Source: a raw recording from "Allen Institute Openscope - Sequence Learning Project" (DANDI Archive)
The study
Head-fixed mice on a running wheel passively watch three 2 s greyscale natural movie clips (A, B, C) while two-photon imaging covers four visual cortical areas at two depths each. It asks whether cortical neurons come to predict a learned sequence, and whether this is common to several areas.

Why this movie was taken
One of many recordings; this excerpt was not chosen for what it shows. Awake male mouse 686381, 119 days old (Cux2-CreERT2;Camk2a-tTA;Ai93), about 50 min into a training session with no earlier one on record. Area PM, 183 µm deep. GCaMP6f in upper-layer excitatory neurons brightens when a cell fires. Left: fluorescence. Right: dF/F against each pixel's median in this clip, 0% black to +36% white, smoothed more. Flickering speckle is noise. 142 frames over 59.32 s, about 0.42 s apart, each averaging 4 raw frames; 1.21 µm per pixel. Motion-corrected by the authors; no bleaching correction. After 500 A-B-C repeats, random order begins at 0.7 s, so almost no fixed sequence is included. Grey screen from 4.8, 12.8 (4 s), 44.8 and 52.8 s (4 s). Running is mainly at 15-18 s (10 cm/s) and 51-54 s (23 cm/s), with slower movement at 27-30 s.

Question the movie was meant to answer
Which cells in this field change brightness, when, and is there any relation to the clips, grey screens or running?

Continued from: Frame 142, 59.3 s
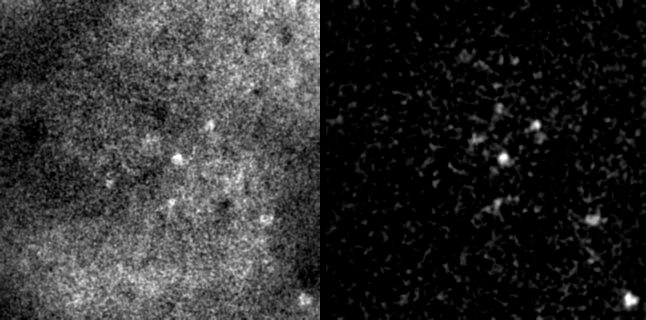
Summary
Upper-layer excitatory neurons of area PM fire in short, sparse bursts. Calcium enters with each spike, GCaMP6f brightens, and the signal fades as calcium is cleared. The active set changes from second to second, but many of the same cells return, at a repeatable phase of the same clip. One neuron bursts as clip C ends (for example 0.8, 8.8, 22.7, 26.9, 42.9, 44.5 and 50.9 s), a corner cell just after C begins, two cells within about 1 s of A beginning (27.3–28.2, 31.5–31.9 and 51.3–51.7 s), and a central cell as B ends (21.0, 24.8, 30.7, 34.9 and 58.5 s). Others fire in grey. Several cells were active together at 17.7, 45.9–47.1 and 51.3–53.4 s, while no soma was convincing at times such as 26.1 s. Diffuse signal rose and fell with the clips. The tissue pattern gave no evidence that shifts of focus caused the exchanges of cells.

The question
The movie shows a clear relation to the clips and a weaker one to grey and running. With the recorded clip identities, the late-C neuron fired around the end of all nine C presentations and not otherwise; the corner cell followed all eight C onsets within the clip, with one weaker rise early in A; the late-B neuron fired in all five B presentations; one A cell responded in most of eleven A presentations, and another clearly in six of ten, failing in several. Of 42 source positions, 20 were related to stimulus type (p < 0.05 against shuffled labels), compared with about 5% when the same traces were shifted in time. In other work nearly all AM–PM neurons were movie-tuned, whether mice ran or not (PMC10619982). Two cells fired mainly in grey, one in three of the four grey periods and one in the second half of both 4 s periods. Running was not required, since most of these responses occurred at rest. More sources were up in the running blocks (about 3.4 per frame against 1.2 at rest), and several cells had their largest response then, but two bouts, overlapping clip changes and grey, cannot prove a gain effect. Sequence prediction cannot be tested with almost no fixed sequence here.

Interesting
1. Two neurons fire at the end of B and at the end of C, whatever comes next. I am confident of the timing. Late clip content is the simplest cause; a learned expectation of the next clip is possible but unlikely to be decided here. Compare the same cells before training, and with clips cut short or extended.

2. Clip A recruits a central cell and then a second cell about 90 µm away, in the same order at 27.3–27.7 and 51.3–51.7 s, both during movement and more strongly than in most A presentations at rest. The shared tuning is fairly certain; the gain change is only suggestive. Compare many A presentations matched for running and pupil size.

3. Diffuse signal follows clip identity and phase: these account for about 83% of its variance, against 50% on average and at most 62% with shuffled clip labels. It matches a simultaneously recorded AM plane (r = 0.82) and has a similar course in PM of this mouse four days later. It could be widespread neuropil input or stray screen light; brain movement is unlikely to be the main cause. Record with the laser off while the clips play.

